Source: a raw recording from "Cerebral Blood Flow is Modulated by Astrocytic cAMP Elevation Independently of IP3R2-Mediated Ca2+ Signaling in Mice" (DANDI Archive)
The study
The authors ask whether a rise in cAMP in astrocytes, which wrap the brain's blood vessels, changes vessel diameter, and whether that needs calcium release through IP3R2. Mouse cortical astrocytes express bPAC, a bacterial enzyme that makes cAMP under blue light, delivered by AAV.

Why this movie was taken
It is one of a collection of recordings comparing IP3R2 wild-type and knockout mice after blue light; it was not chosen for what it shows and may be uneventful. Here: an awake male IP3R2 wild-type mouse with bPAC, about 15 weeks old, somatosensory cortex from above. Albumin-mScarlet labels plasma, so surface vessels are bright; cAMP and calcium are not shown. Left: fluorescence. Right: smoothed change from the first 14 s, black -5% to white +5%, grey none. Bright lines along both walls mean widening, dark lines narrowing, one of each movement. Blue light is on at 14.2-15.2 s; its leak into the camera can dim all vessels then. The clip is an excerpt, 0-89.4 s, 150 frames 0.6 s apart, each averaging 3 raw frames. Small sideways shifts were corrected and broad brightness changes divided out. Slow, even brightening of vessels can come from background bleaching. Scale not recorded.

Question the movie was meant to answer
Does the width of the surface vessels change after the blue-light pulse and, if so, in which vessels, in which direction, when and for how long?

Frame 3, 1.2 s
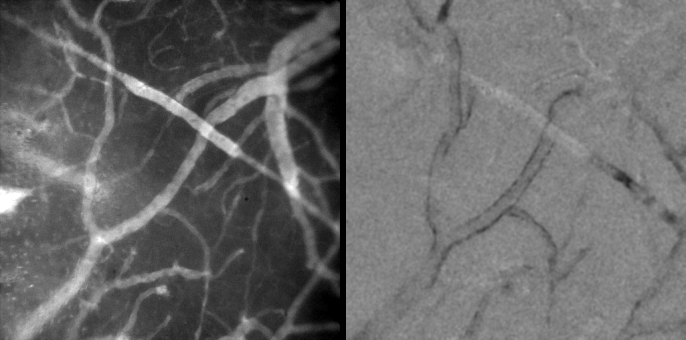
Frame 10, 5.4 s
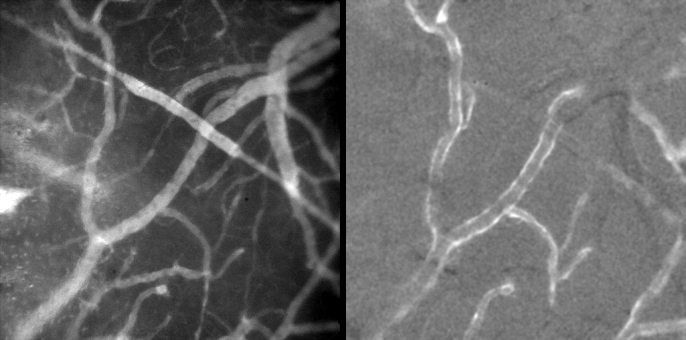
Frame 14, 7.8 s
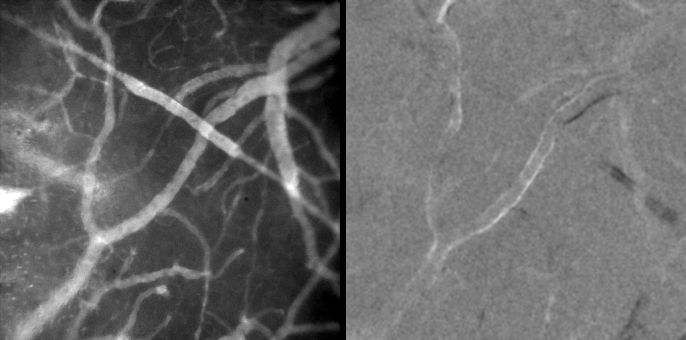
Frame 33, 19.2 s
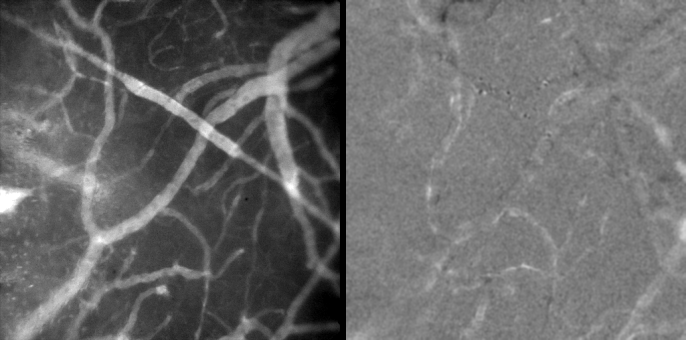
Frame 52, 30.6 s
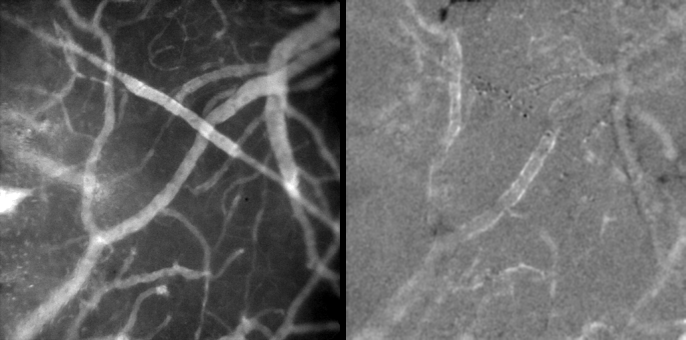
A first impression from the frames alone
Two fixed segments of the straight vessel narrow and reopen within single frames, independently of the arteries. At 1.2, 7.8 and 12.6 s the far stretch darkens in two separate short segments with a less changed piece between them. At 2.4 s nearly the same segments are bright, and the pattern recurs at 66.0 and 89.4 s. The locations repeat while the sign flips within about 1 s. Several events occur while the arteries are steadily narrow, so compression by widened arteries is excluded. A whole-vessel pressure change would not select fixed segments. Possible causes are a soft-walled dural or bridging vein partly collapsing at weak points, sphincter-like contractile segments, or pressing of the dura during movement. Dural identity is a guess.

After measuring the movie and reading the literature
A brain-surface vessel repeatedly pinches at fixed places
In one awake mouse, a straight vessel over the cortex narrows and reopens within about a second, again and again, along the same two stretches, while its wider neighbouring part brightens at the same moments; it does this before and after the light pulse, and the cause, perhaps a soft vein squeezed by body pressure or breathing, was not tested.

What is untested comes first. Nothing here records breathing, pressure, treadmill, depth or flow, so the cause and even the identity of the vessel are inferred. The finding rests on one vessel in one movie, and 0 of 5 other movies showed the same narrowing.

A straight vessel crosses the field. Its middle is wide and bright; beyond an abrupt step it becomes thin. The first reader saw two pieces of the thin part darken and brighten at fixed places. That is right. After straightening the vessel, the two stretches rise and fall together (r=0.93; shifted controls within about +/-0.29). When dark frames are chosen from the far stretch alone, the near stretch is narrower in 18 of 18; chosen the other way, the first half of the far stretch is narrower in 20 of 20 frames, 15 of 15 runs. Width drops about one of 6.6-6.8 px and signal by 28-32%, which defocus would not do. The last half of the far stretch dims by about 18% with almost no narrowing. The trough in the near stretch keeps its place within a few pixels; in the far stretch it roams over some 20 px.

The reader missed the partner. The wide part brightens in 19 of 20 dark frames and 15 of 15 runs, also after subtracting local background. But it does not widen, so displaced blood is a guess; depth, blood content or focus could do it.

Arteries are not the main driver: with arteries narrow and steady the stretches still correlate at 0.92, and in the two big dilations the thin part is open. Still, artery and image-shift signals together explain 42% of the near stretch, so brain movement takes part. Light is not the cause: correlations are the same before and after the pulse.

I favour passive collapse of a soft vein under brief pressure swings. A tube with uneven support would pinch at fixed places, contrary to the reader's argument. The quiet piece lies where a pial vein crosses or joins, so there may be one interrupted stretch. Sphincter muscle is unlikely but untested.

Averaging cannot make a narrow two-walled change, but it can distort its rhythm: at 0.6 s per frame, breathing near 2.1 or 2.9 Hz would look like 0.4 Hz. The excerpt covers 90 s, and projection flattens depth, so collapse towards or away from the viewer is unresolved.

The nearest paper opened, PMC11931294, reports quick narrowing of draining and meningeal veins at locomotion onset. What remains new is the fixed stretches, the sub-second to one-second reversals and the opposite neighbour. The source paper and Gao and Drew 2016 could not be read.

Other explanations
1. Aliased breathing as driver. Frames are 0.6 s averages at 1.67 Hz, so motion above 0.83 Hz folds back; breathing near 2.1 or 2.9 Hz would appear near 0.4 Hz, where power concentrates; mouse breathing nominally 2.5 Hz (PMC6893036). Against: averaging attenuates about five-fold (my calculation), implying near-complete closure each breath. A version of the pressure account that changes rhythm, not narrowing. Test needed: raw frames; not available. About 30% as a contributor.
2. Active sphincter-like contraction. For: fixed site. Against: 0.6 s reopening is fast for smooth muscle (general knowledge) and separated stretches act together at zero lag. No muscle marker. About 7%.
3. Depth, tilt or focus motion. For: 42% of A explained by artery plus shift signals; wide part vs x shift r=-0.70; wide part brightens without widening. Against for A and first half of B: width and integrated signal fall together, opposite of defocus, in all selected frames; centre moves <=0.16 px. Not excluded for the second half of B or for the wide part. About 15% as main cause of the pattern as a whole.
4. Squeezing by dilating arteries. In 58 steady narrow-artery frames A and B still correlate 0.92 with 7 dark frames; during the two largest dilations A is brighter (+2.2%, +2.0%). But arteries are somewhat dilated in a few dark frames (14, 103, 104). About 3%.
5. Normalisation or display artefact. Background beside the wide part does not follow A (r=-0.05), and the wide part minus that background still does (r=-0.69; +3.3% of its contrast in dark frames). Under 3%.
6. Optical masking explains the gap. The crossing vein changes oppositely by only 0.14-0.17 of A, too little to cancel it additively; absorption, support or a junction remain open.

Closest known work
NEAREST OPENED: PMC11931294 (passages read): fast initial fall in haemoglobin, with narrowing in an example, in draining and meningeal veins at locomotion onset, awake mice, thinned window. Same: quick venous narrowing in the awake animal. Left as new: fixed pinch stretches along one vessel, repeated reversal in 0.6-1.2 s, and the opposite brightness of the adjoining part.
PMC4181491 (opened; abstract by Gao and Drew): most dural vessels constrict during locomotion (-11%), a few dilate, pial vessels dilate. Differs: locomotion response; no fixed segments or sub-second flips in the abstract.
PMC4764666 (Gao and Drew 2016, full paper): could not be opened; it may contain related traces, which limits the novelty claim.
PMC13171100 (passages): locomotion-linked dural constriction; no pinch sites in passages read.
PMC6893036 (passages): breathing and oxygenation, not vein calibre.
PMC8802326 (passages): natural behaviours raise intracranial pressure; a possible driver.
PMC4582247, PMC13715903 (search openings only): hypothesis and model of pressure-driven vein collapse.
PMC6971292 (search opening only): precapillary sphincters, arteriolar.

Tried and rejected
Rejected: noise, repeated frames and background change; registration wander (centre shift <=0.16 px; trough in A fixed); selection bias (width tested in frames chosen from the other stretch, 18/18 and 20/20); fit-window dependence (four further windows, 18/18); event threshold (A narrower in 29/29, 20/20 and 7/7 frames at three other cut-offs; wide part up in 27/29, 19/20, 7/7); normalisation for the wide part; defocus as cause of narrowing in A and first half of B; artery compression; light response; simple additive masking of the gap.
Came out against my reading: no widening of the wide part; second half of B dims without narrowing; trough in B not at one point; 42% of A explained by artery and shift signals; no narrowing in the 421 spots; at 2.4 s B is not wider.
Could not be run: raw-rate, breathing, pressure, depth and flow tests. A travelling squeeze faster than 0.6 s is not excluded.

